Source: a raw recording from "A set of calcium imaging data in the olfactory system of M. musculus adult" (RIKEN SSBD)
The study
Two-photon GCaMP imaging in living adult mice of sensory neuron cell bodies, their axon terminals in olfactory bulb glomeruli, and mitral/tufted cell dendrites and cell bodies. The collection was made to compare activity during nasal airflow with activity during odors at several dilutions.

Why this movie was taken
It is one trial of a series and tests an increase in nasal airflow (rates unknown) under artificial sniffing, one cycle per 0.6 s (inferred). The tissue is olfactory bulb glomeruli, with signal inferred to be in mitral/tufted cell dendrites; the GCaMP variant is not recorded. Both panels show the same 469 x 24 µm strip. Top: gray fluorescence, fixed contrast. Bottom: dF/F against the mean of 36-41 s; black no change, red +30%, yellow +80%, white +150% or more, blue -25%, cyan -50%. There are 270 frames, 0.104 s apart, each the mean of 3 scans (about six frames per sniff cycle), from 36.0 to 63.9 s of a 70 s recording. Stimulus times are not recorded; onset near 43 s is only inferred from sampled trials of the series, and the end is unknown. The dF/F is blurred (4 µm), and motion and bleaching are not corrected. The recording was not chosen for what it shows and may be uneventful.

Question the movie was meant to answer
Does fluorescence in these glomeruli change when nasal airflow is increased, and if so when, where and in which direction?

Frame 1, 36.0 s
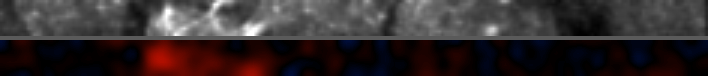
The strip crosses several olfactory bulb glomeruli, the neuropil balls where axons of sensory neurons sharing one odorant receptor release glutamate onto mitral and tufted cell dendrites. The GCaMP signal is thought to come from those dendrites, so brightness follows their calcium, raised by synaptic input and by spikes spreading into the tuft. External tufted cells can amplify this input in bursts, while periglomerular and short-axon cells restrain it. In other work, many olfactory sensory neurons also respond to mechanical force, so airflow alone can drive glomeruli. The experiment asks whether stronger flow excites these dendrites, or suppresses them through inhibition.

The increase has probably not begun. Finely textured neuropil fills at least three or four territories, parted by dark gaps that are probably glomerular borders or vessels. One territory, left of the strip's middle, contains bright, branching processes, probably thick dendrites with more indicator or higher resting calcium. Its dendrites are already active: two patches stand roughly 20–30% above their own baseline mean, while the neighbours stay near zero with only weak, noise-like mottling. This is probably a spontaneous or sniff-driven burst confined to one glomerulus's dendrites; a single frame cannot separate that from slight tissue movement beneath bright processes.

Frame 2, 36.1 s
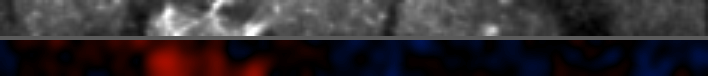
The active glomerulus holds its raised calcium: the same two dendritic patches stay roughly 20–30% above baseline, joined by a weaker rise between them. Their persistence over 0.1 s makes single-frame noise an unlikely cause. It fits a burst whose signal lingers because calcium clears, and GCaMP releases it, more slowly than this interval. The glomerulus's edge and bright processes also stay in place between the two frames, so no new tissue movement is evident, although a displacement relative to the baseline average remains possible.

The glomeruli farther along the strip, beyond the active one, look slightly dimmer. This dip is faint and patchy, no larger than the flicker seen already, so it is not evidence of lateral inhibition. About a sixth of a sniff cycle has passed, too little to tell whether the active dendrites follow the sniff rhythm or burst spontaneously.

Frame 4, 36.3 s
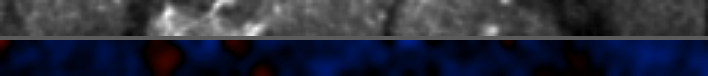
The active glomerulus is losing its raised calcium: its two dendritic patches shrink and fade stepwise, from roughly 20% above baseline to under 10% in 0.2 s, and the weaker rise between them is gone. This fits dendrites falling silent after a burst, as pumps and exchangers clear calcium and GCaMP releases it. The fall is fast for a slow indicator, so the time course alone cannot prove it.

The other glomeruli also slip slightly below their means, on both sides of the active one. Such a shared dip, partly included in the active glomerulus's decline, argues against inhibition spreading from one side. It is probably the trough between sniffs, when sensory axons release less glutamate and the dendrites fall below an average that includes sniff peaks. A small focus shift could also dim the strip, though the bright processes stay in place. Only repetition at 0.6 s would support sniff locking.

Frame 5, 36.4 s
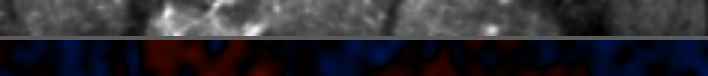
The dendrites' calcium signal recovers along most of the strip: the active glomerulus rises again to roughly 10% above baseline, now as a broad patch across its bright processes instead of two spots. The neighbouring glomeruli climb out of their shared dip, and the one right of the strip's middle edges slightly above its mean, while the farthest right remains just below.

A rise about 0.1 s after the low point could be the next sniff's sensory input beginning to depolarize the tufts, with the active glomerulus most strongly driven. The timing suits a 0.6 s cycle, but no full cycle has been seen. Because nearly all territories shift together by only a few to about 10%, a small focus change or brain pulsation explains it equally well. This quick reversal weakens my earlier reading of one burst ending in a single glomerulus. It is baseline fluctuation so far, with nothing to suggest the airflow increase has begun.

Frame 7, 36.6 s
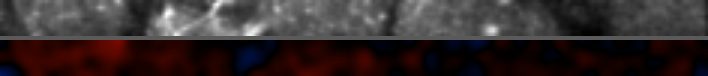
Calcium rises briefly across nearly all the glomeruli, then becomes uneven. At 36.5 s most of the dendritic neuropil sits a few percent to about 10% above its mean. By 36.6 s the leftmost glomerulus has climbed further, to roughly 15%, while the glomerulus with the bright processes falls back toward baseline and those farther right hover near zero.

This high phase comes 0.5–0.6 s after the first one, as expected if each sniff delivers a small pulse of sensory input to the tufts. But a different glomerulus now leads, so the repeat is weak support. Glomeruli could peak at different sniff phases, because their sensory inputs and local inhibition differ. A slight tilt or focus shift could also do this: the leftmost neuropil's fine texture changes a little, although the bright processes hold their place. The earlier picture of a single active glomerulus no longer holds. These are small baseline fluctuations, probably before any airflow increase.

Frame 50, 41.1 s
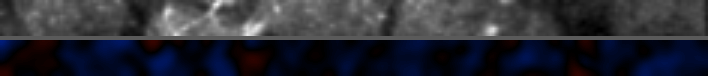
The glomeruli keep one resting state over these 4.5 s, a small calcium ripple paced by the sniff in every territory. Their dendrites rise and fall about every 0.6 s, cycle after cycle, by roughly 5–9% from trough to crest, most at the far right. Slower swells ride on this, such as a brief rise of about 10% in the bright-process glomerulus near 37.2 s. The last cycle shows the ripple: low at 40.5–40.6 s, higher at 40.8–40.9 s, low again at 41.1 s.

That regular repetition, over seven cycles, makes sniff-paced sensory input the likely source of much of this fluctuation. The leftmost glomerulus peaks about 0.1 s after the right-of-middle one on average, so sensory drive or local inhibition may differ in timing between them. Sideways tissue movement is only about 0.1 µm, but a focus shift at the same rhythm could contribute. No sustained excitation or suppression has appeared, as expected if the airflow increase has not yet begun.

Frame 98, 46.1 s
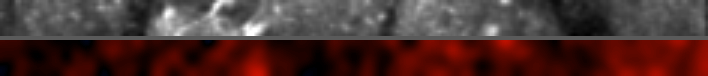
Nearly all the glomeruli are excited abruptly from about 43.6 s, and the leftmost leads. Its dendrites begin to rise about 0.1 s before the others and average roughly 50% above baseline at 43.8 s, about 70% at the brightest point, then fall to about 10% by 45.5 s. The far-right glomerulus reaches roughly 40% at 43.9 and 44.4 s and keeps a distinct pulse on each sniff. The right-of-middle glomerulus pulses to 16–20%, and the neuropil just left of the middle gap rises least sharply. The bright-process dendrites build more slowly to about 27% by 44.5 s and stay near 25% until 45.0 s, as if their sniff pulses fuse.

The timing fits the airflow increase. Stronger flow probably makes sensory axons release more glutamate, by mechanical stimulation or by carrying in more ambient odor; in anesthetized rats, switching deodorized airflow on changed firing in about a quarter of mitral cells [PMC3027679]. The leftmost glomerulus's rapid fall suggests fast adaptation, presynaptic inhibition or a response to the flow step itself. The unequal sizes and start times, with almost no sideways movement, argue against a uniform tissue shift. By 46.1 s all territories have fallen to roughly 3–13% above baseline. No glomerulus is suppressed.

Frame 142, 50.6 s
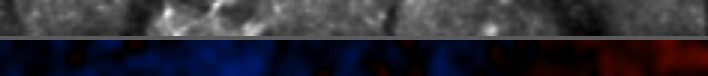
The excitation wanes at different rates in different glomeruli. The far-right dendrites still pulse with each sniff, but their peaks shrink from about 23% above baseline at 46.2 s to about 8–12% near 49 s, before a partial recovery to about 17% at 50.4 s. The right-of-middle glomerulus pulses to 12–14% until about 47.4 s, then fades to its small resting ripple, and the leftmost is already close to rest. Sensory axons adapting, or interneurons restraining their release, could produce this decline while the flow stays raised.

The bright-process dendrites lose their remaining rise by about 47.6 s and then drift slightly low. In the last cycle they stay roughly 3–6% below baseline and show no clear peak when their neighbours rise. Weaker sensory input or local inhibition could lower their calcium; in other work, suppressed mitral/tufted calcium during odor nearly always came with reduced glutamate input, giving little evidence for lateral inhibition [PMC8059884]. The dip is small enough for bleaching or a slight focus shift to explain. Whether the airflow has ended or the input has adapted cannot be told.

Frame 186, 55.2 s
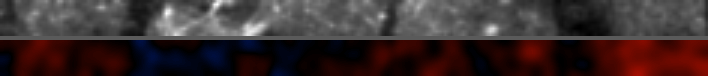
The far-right glomerulus settles into a steady, modest response. Its dendrites pulse on every sniff to roughly 11–15% above baseline and return near zero between pulses, as from about 12% at 54.6 s to 1% at 54.9–55.0 s and 13% at 55.2 s. These swings are only about a third larger than at rest and well below the first 40% peaks, so its drive has adapted strongly and then held a plateau. The simplest reading is that the airflow is still raised and its sensory axons still release extra glutamate.

The right-of-middle and leftmost glomeruli keep close to their resting ripple, with peaks of roughly 4–8%. The bright-process dendrites sink to about 10% below baseline near 53 s and partly recover, almost reaching baseline at the 55.2 s peak. Their sniff ripple is the weakest of all, about 2–3% from trough to crest. Lower tonic firing or weaker input could do this, and because brighter and dimmer parts lose similar fractions, bleaching or a small focus change cannot be excluded.

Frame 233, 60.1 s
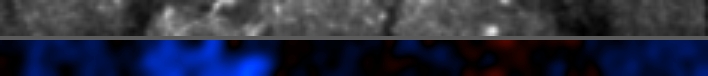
The far-right glomerulus loses its extra excitation: after a last raised pulse of about 8% at 55.8 s, its dendrites sink below baseline by about 56.7 s and then ripple between roughly 2% and 10% low. The leftmost glomerulus also drifts to about 7% below baseline, while the right-of-middle one and the neuropil beside the bright processes stay near zero. This step down probably marks the end of the airflow increase, with sensory axons releasing less glutamate, although late adaptation would look similar.

The bright-process dendrites fall much further, from about 5% low at 55.7 s through about 10% near 56.5 s to 15–19% by 58.4 s, and stay there with small sniff ripples. The loss stops sharply at this territory's edge, and a bright spot in the right-of-middle glomerulus keeps its brightness, so uniform bleaching is unlikely. Withdrawn tonic drive or lasting inhibition could lower their calcium. But the thick processes dim most, and their pattern matches its earlier form less well than the neighbours' does, so a local focus change or bleaching is at least as likely. Suppression by airflow is not shown.

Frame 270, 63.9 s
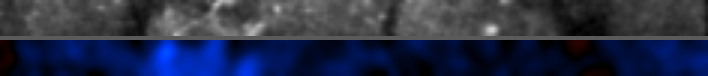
The glomeruli have settled into a weak, sniff-paced rhythm, with no return of the strong pulses. Over this cycle, dendrites left and right of the middle gap move from about 4% below baseline at 63.3 s to about 1–2% above at 63.5 s, then dip again by 63.9 s; the leftmost glomerulus peaks slightly later, near 63.7 s. The far-right glomerulus still pulses by a similar amount, from about 9% to 3% below baseline, so it keeps an ordinary sniff input around a lower mean and has lost only its extra drive, as expected if the airflow increase has ended.

The bright-process dendrites remain roughly 12–18% low. An afterhyperpolarization, which I offered earlier, now seems too brief; lasting inhibition or lost tonic firing remains possible. The loss is deepest along the bright processes, about 30% there against 12% in the dimmest parts, so local focus drift or bleaching gains weight.

Overall, the movie supports transient, uneven excitation, strongest but brief in the leftmost glomerulus and longest at the far right; suppression is unproven.

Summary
In each glomerulus, sensory axons excite mitral/tufted cell dendrites, while local interneurons restrain them. GCaMP, inferred to be in those dendrites, reports their calcium. Before about 43.5 s all territories rippled with the 0.6 s sniff by roughly 5–9%. From about 43.6 s nearly all were excited. The leftmost glomerulus led by about 0.1 s and rose most, averaging about 50% above baseline at 43.8 s, but was near 10% by 45.5 s. The far right pulsed to about 40%, faded to 8–12% near 49 s, then held sniff peaks of about 11–15% until 55.2 s. The bright-process dendrites reached about 27% at 44.5 s and lost the rise by about 47.6 s; right-of-middle and the neuropil left of it reached about 20%. Stronger flow probably increased sensory glutamate release, by mechanosensitivity or by carrying in more ambient odor. Around 56–57 s the far right and leftmost slipped 5–10% below baseline. The bright-process dendrites sank further, to 15–19% low after 58 s.

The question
Yes, as a change in time, though one trial cannot prove its cause. Fluorescence rises in all five territories from about 43.6 s, close to the inferred onset, so excitation is the supported direction. It is strongest and briefest in the leftmost glomerulus, smaller and slower in the bright-process one, and longest at the far right, ending near 56 s. An amyl acetate trial of the same strip lacks these large leftmost and far-right rises and instead excites the right-of-middle glomerulus from about 44 to 55 s, so the pattern depends on the stimulus. The later bright-process decrease is not evidence of airflow suppression: it follows almost the same course, to about 16% low after 58 s, in the odor trial. Sideways movement stayed below about 0.3 µm, but focus and bleaching are uncontrolled, and stimulus times and repeats are missing.

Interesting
1. The leftmost response collapses within about 2 s, while the far right keeps a raised plateau for about 12 s. Fast sensory adaptation, presynaptic inhibition or sensitivity to the flow step could explain the first. The odor trial also gives a brief 10% leftmost rise at 43.6–43.8 s, which hints that this glomerulus senses a switching transient. The difference is secure, its cause uncertain. Imaging axon terminals and dendrites together during repeated flow steps would separate these.

2. The bright-process signal drops near 56–58 s after stimulation in both trials. Lost tonic drive after stimulus offset is possible, but so is bleaching or focus drift repeated across trials, and the thick processes lose most. In other work, suppressed mitral/tufted calcium during odor nearly always came with reduced glutamate input, giving little evidence for lateral inhibition [PMC8059884]. Confidence is low. A no-stimulus trial of equal length and a calcium-insensitive red marker would test it.

3. At 44.4–45.0 s bright-process calcium stays near 25% while the far right swings between about 17% and 42%. Bursting tufted cells or slower calcium clearance could fuse pulses. Confidence is moderate to low. Faster imaging across several sniff rates, with identified cell types, would distinguish these.

